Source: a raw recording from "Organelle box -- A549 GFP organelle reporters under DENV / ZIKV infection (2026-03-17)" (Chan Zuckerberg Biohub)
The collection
Live A549 human lung adenocarcinoma cells, each well carrying one GFP-tagged organelle marker, were imaged in 3D every 6 hours on a spinning-disk confocal, in two uninfected wells, a Dengue-virus well and a Zika-virus well, to record organelle reporters over time with and without infection. Nobody chose this field for what it shows, and it may be uneventful.
This movie: one field of well D3, to which Zika virus was added. Left panel: GFP-tagged ACTB, a marker for the actin cytoskeleton, as a maximum projection that may not span the cells' whole depth. Right panel: label-free phase of the same field, one plane, reconstructed from brightfield. Five frames, at 0, 6, 12, 18 and 24 h after the first; filming began a few hours after virus was added, and the dose is not given. Scale 0.353 µm per pixel. GFP is shown at fixed contrast with gamma 0.7, and the brightest parts can saturate. No channel reports which cells are infected. Bleaching, drift and focus are uncorrected. Cells can move, divide or detach unseen between frames. Other movies with this marker show Zika, Dengue and uninfected fields; fields of one well may overlap and are not independent replicates.

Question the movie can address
Do the GFP-ACTB signal, cell shape and cell cover change over 24 h in a Zika-exposed well, and if so how?

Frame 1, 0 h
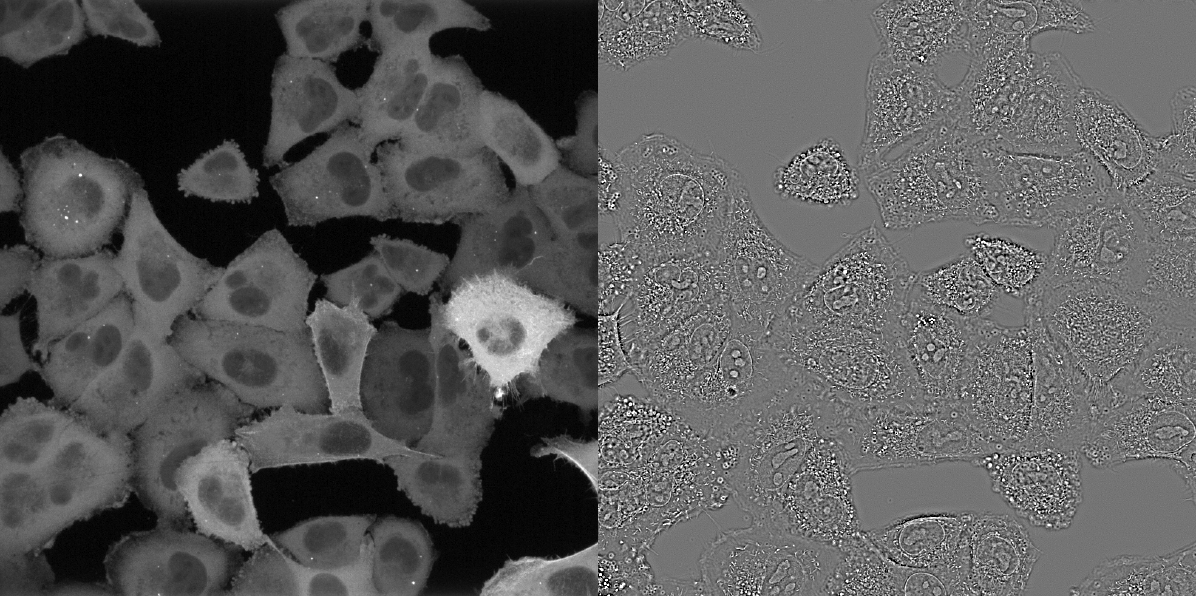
These A549 lung epithelial cells are still mostly attached and spread, in cohesive patches separated by bare substrate. Their actin cycles between soluble monomers and filaments: polymerisation pushes edges outward, while myosin pulling on bundles tenses the cortex and shapes the cell. GFP-ACTB reports both pools, so the smooth cytoplasmic glow in most cells probably contains much unpolymerised actin, and the dimmer nuclei fit actin's known export from the nucleus. Filament-rich structures stand out at fringed free margins, in fine spikes around the brightest cell, and in bundles along a few concave edges, where tension is probably carried between adhesions. That cell's overall brightness more likely reflects high reporter expression than extra polymerisation, since neighbours already differ widely. Several cells have lobed or multiple nuclei, and phase shows nucleoli and granular cytoplasm.

Zika enters by endocytosis and replicates on ER membranes; in other work, it remodels the cytoskeleton around replication sites and can kill cells. Here virus was added a few hours ago, but nothing identifies infected cells. The small, compact, granular cells could be stressed, newly settled or simply poorly spread. The test is whether actin distribution, spreading and cover change from this varied starting state.

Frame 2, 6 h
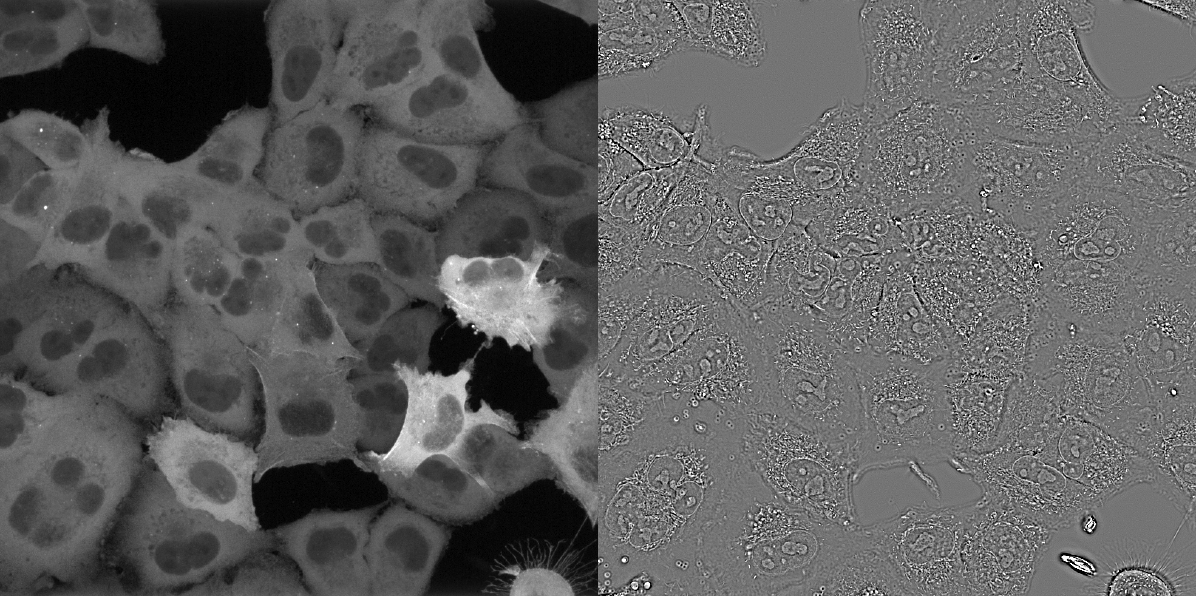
The epithelial cells are closing ranks: they have spread and moved into nearly half of the bare substrate that separated the patches, which falls from about 28% to 16% of the field. Actin polymerisation at free margins, with new adhesions, probably drives this, helped by division or cells entering the field. The brightest cell now has its paired nuclei to one side and a broad, spiky margin toward the remaining gap, suggesting polarised protrusion. Below it, across that gap, lies a second cell almost as bright, though only one such cell was visible before. The two are probably sisters from an unseen division, because reporter level would be shared; a migrant or increased expression remains possible. The second cell's concave edges are lined with actin, consistent with myosin tension between anchored corners.

At the lower margin, one cell is rounded, with fine actin-containing fibres radiating to the substrate. These are probably retraction fibres, left as a spread cell rounds up for mitosis or begins to detach; no chromosome marker separates the two. The compact granular cells are no longer distinct, favouring delayed spreading over irreversible injury, if they stayed. Nothing yet suggests widespread virus-induced cell loss.

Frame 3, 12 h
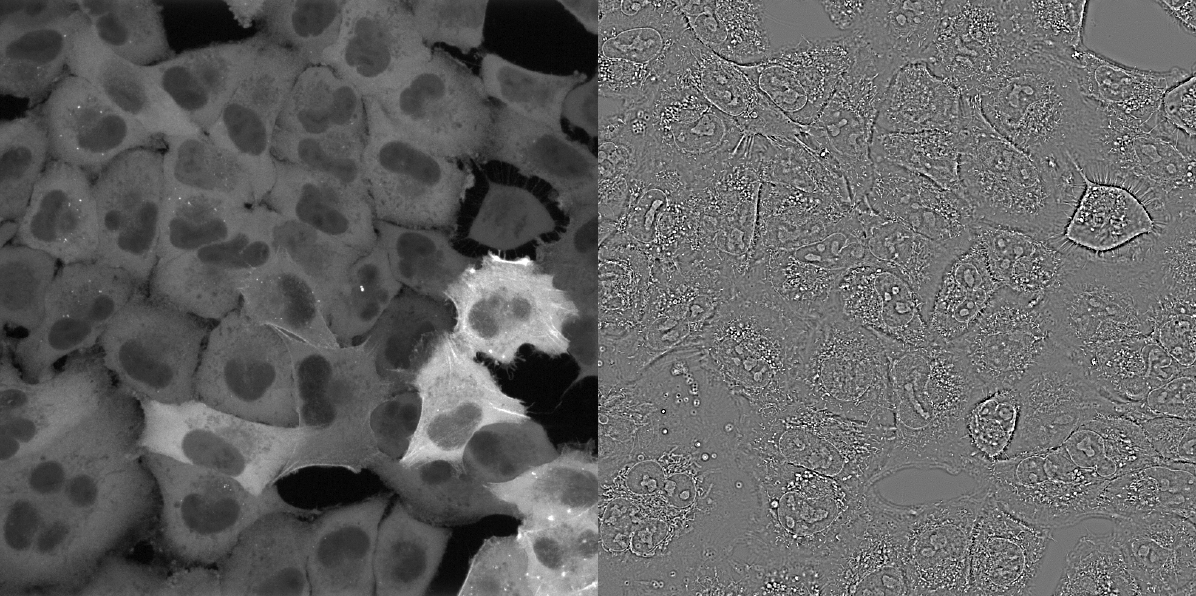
The epithelium is still sealing: cells now fill nearly all of the large upper-left opening, and the lens-shaped gap below has narrowed. Actin lines that gap's concave upper edge, so contractile tension may help closure alongside spreading. The brightest cell has spread more evenly, with its nuclei now central, so its earlier polarity was transient. Straight actin bundles reach its margins, and a strong concave band probably bears tension. Its labelled neighbour has extended to meet it.

Just above, one cell has pulled its body inward, leaving fine fibres across a newly bared rim. The indistinct nucleus in its GFP-ACTB image and its granular, bright-edged body in phase fit early mitotic rounding. Uninfected cells in this series round up inside the same fibre-crossed bare rim, so nothing about this retraction needs the virus. This cell is still angular, however, and injury is not excluded. Where the earlier rounded cell sat, flattened, strongly labelled cells now lie. Division and respreading would explain this, as would its loss and a neighbour's arrival. One local retraction amid rising cover is not evidence of widespread Zika damage.

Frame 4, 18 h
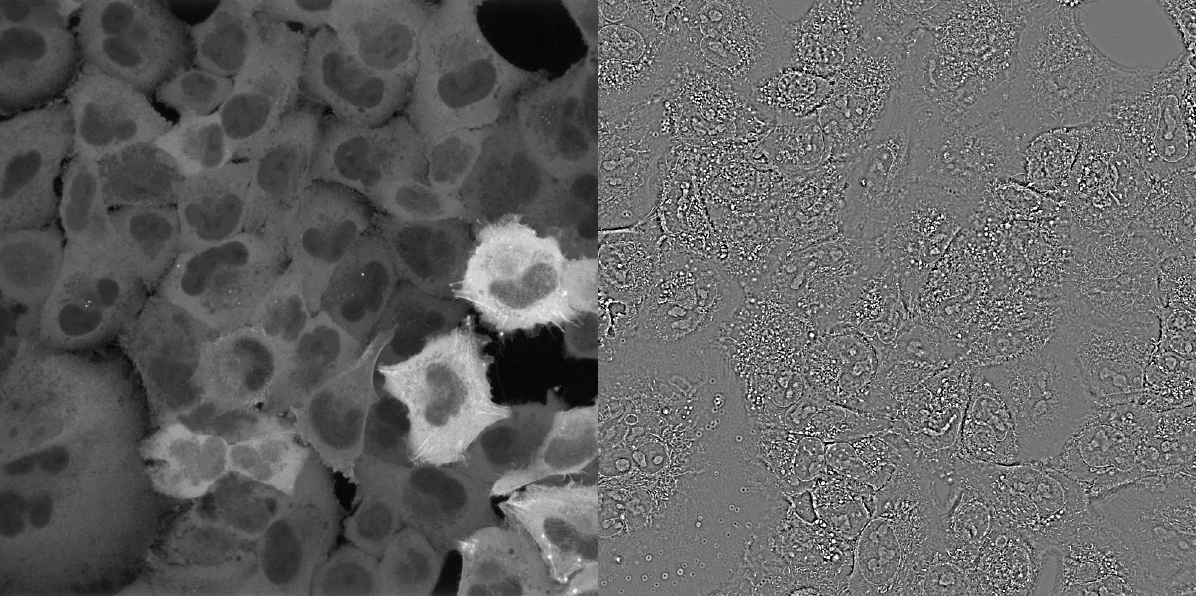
The epithelium is still closing, now covering about 96% of the field, and probably still dividing. The lens-shaped gap has shrunk to a small remnant as the cell above it moved downward, with a ragged margin in front and a tapered, actin-edged tail behind. That polarity favours crawling more than the contractile closure suggested at 12 h.

To its left, two adjoining, similarly labelled cells now occupy the place of one bright cell. They are probably daughters, because reporter level would be shared between them.

The bare rim around the retracted cell is covered again, so that retraction was either reversible, a division, or a loss filled by neighbours. The brightest cell's strong concave actin band has gone with that gap, and its nuclei now look like one lobed nucleus, so "paired" was uncertain. Its labelled neighbour has become polygonal, with bundles converging on corners that probably anchor tension.

The cell interiors are starting to change. Just below the daughter-like pair, one cell has clear angular spaces flanking its nucleus, poor in GFP-ACTB; the larger is about 12 µm long. They could be early vacuoles or slits between overlapping cells. Phase granules also look coarser in many cells, although focus may contribute. No widespread actin collapse or cell loss accompanies this, so any Zika damage is still subtle.

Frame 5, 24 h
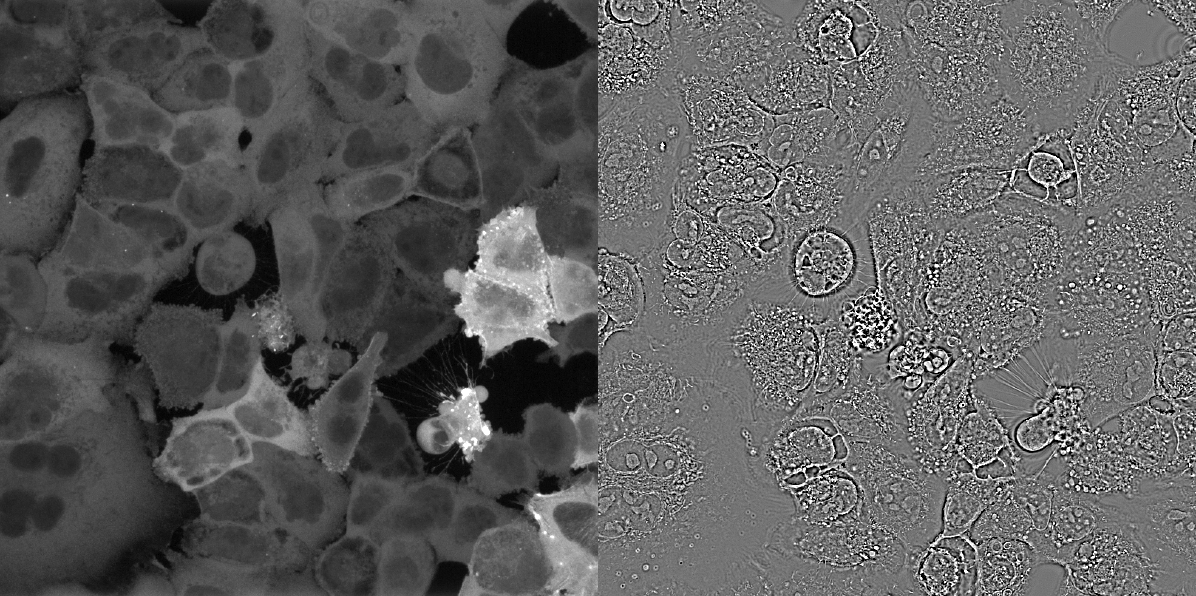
The epithelium has stopped closing: several cells are collapsing, probably dying, and bare substrate has reopened around them, taking cover from about 96% to 92%. The polygonal bright cell lost its cell-wide actin bundles and pulled into a knobbly mass of dense actin clumps with smooth balloon-like blebs. Long retraction fibres still tether it across its former footprint. Strong cortical contraction with blebbing fits apoptosis, though swelling could indicate another lytic death.

To its left, two cells have shrunk into granular or lobulated bodies. A smooth round cell nearby, also tethered by fibres, could be mitotic, but phase shows angular clear spaces inside it, so it may be dying. In several other cells, clear crescent-shaped or polygonal spaces separated by thin strands surround a compact central body. In one bright cell they are dark holes within a continuous GFP-ACTB rim, so they probably lie inside the cell, as large vacuoles or around an engulfed neighbour. Zika causes ER-derived vacuolation and paraptosis-like death in other work (PMC6971992). Two other Zika fields show similar spaces at this time and three uninfected fields show none, so late cytopathic damage is likely, although infection is unmarked.

Two adjoining cells now replace the brightest cell, probably daughters, although blebs and actin puncta suggest stress. Most neighbours remain spread, so damage is patchy.

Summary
A549 cells cover a surface by polymerising actin at their edges, while myosin tension on actin bundles shapes and anchors them. GFP-ACTB reports both soluble and filamentous actin. At 0 h, spread cells formed patches covering about 72% of the field. Cells then spread or moved into the openings, raising cover to 84% at 6 h, 92% at 12 h and 96% at 18 h. Division probably helped: similarly labelled pairs at 6, 18 and 24 h and a rounded cell with retraction fibres at 6 h suggest it, though no division was seen directly. A cell that had retracted at 12 h was not recognisable at 18 h, and its bare rim was covered.

At 18 h, one cell showed possible early vacuoles. Between 18 and 24 h, the strongly labelled polygonal cell apparently collapsed into actin clumps and blebs, still tethered by long fibres. Two dimmer cells shrank to granular or lobulated bodies, local gaps opened, and several cells showed large vacuole-like spaces. Most neighbours remained spread.

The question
Partly answered. Cover rose from 72% to 96% over 18 h, then fell to 92% at 24 h. Three uninfected fields kept gaining cover to 24 h, but so did one of two other Zika fields, and the second only levelled off, so this small fall is local. Shape changed throughout through spreading, polarisation and reversible-looking retraction, with probable death and vacuolation prominent only at 24 h. GFP-ACTB reorganised within individual cells, most strikingly from bundles at 18 h to clumps at 24 h. Median GFP signal within cells fell about a fifth from 0 to 24 h, but the other Zika fields fell by about 4% and 17% and the uninfected ones ranged from a 12% fall to a slight rise, so a Zika effect on signal is not established. The clearest difference is internal: coarse granularity, large clear spaces and shrunken cells at 24 h in all three Zika fields examined, without vacuole-like spaces or shrunken granular bodies in three uninfected ones. In other work, A549 cells begin rounding about 24 h after Zika infection (PMC9431523), which fits this timing. Zika cytopathic effect is therefore likely, but infection is unmarked and all Zika fields come from one well.

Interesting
1. Clear crescent-shaped or polygonal spaces, crossed by thin strands, lie around compact central bodies in several cells at 24 h, with a possible forerunner at 18 h. They could be ER-derived vacuoles, as in Zika-induced paraptosis-like death (PMC6971992), or spaces around engulfed cells. Their presence is fairly certain, their identity is not. Staining for viral envelope protein, ER and plasma membrane, with matched uninfected fields, would separate these.

2. The very large multinucleated cell at the lower left appears to persist from 0 to 24 h and ends broadly spread. Because it was multinucleated at the start, late viral fusion is an unlikely cause; failed cytokinesis or earlier fusion could explain it. I am moderately confident it is one cell. Membrane and DNA labels with frequent imaging would test this, and infection staining would show whether it escaped infection.

3. The dying cells include one with very high reporter signal and two dimmer ones, so strong expression alone does not explain death, though it might sensitise cells. Its probable sister, similarly bright, seems to have divided instead and stayed attached. Confidence is low with three cells. Tracking many infected and uninfected cells with caspase and membrane-permeability dyes would relate expression, infection and death mode.

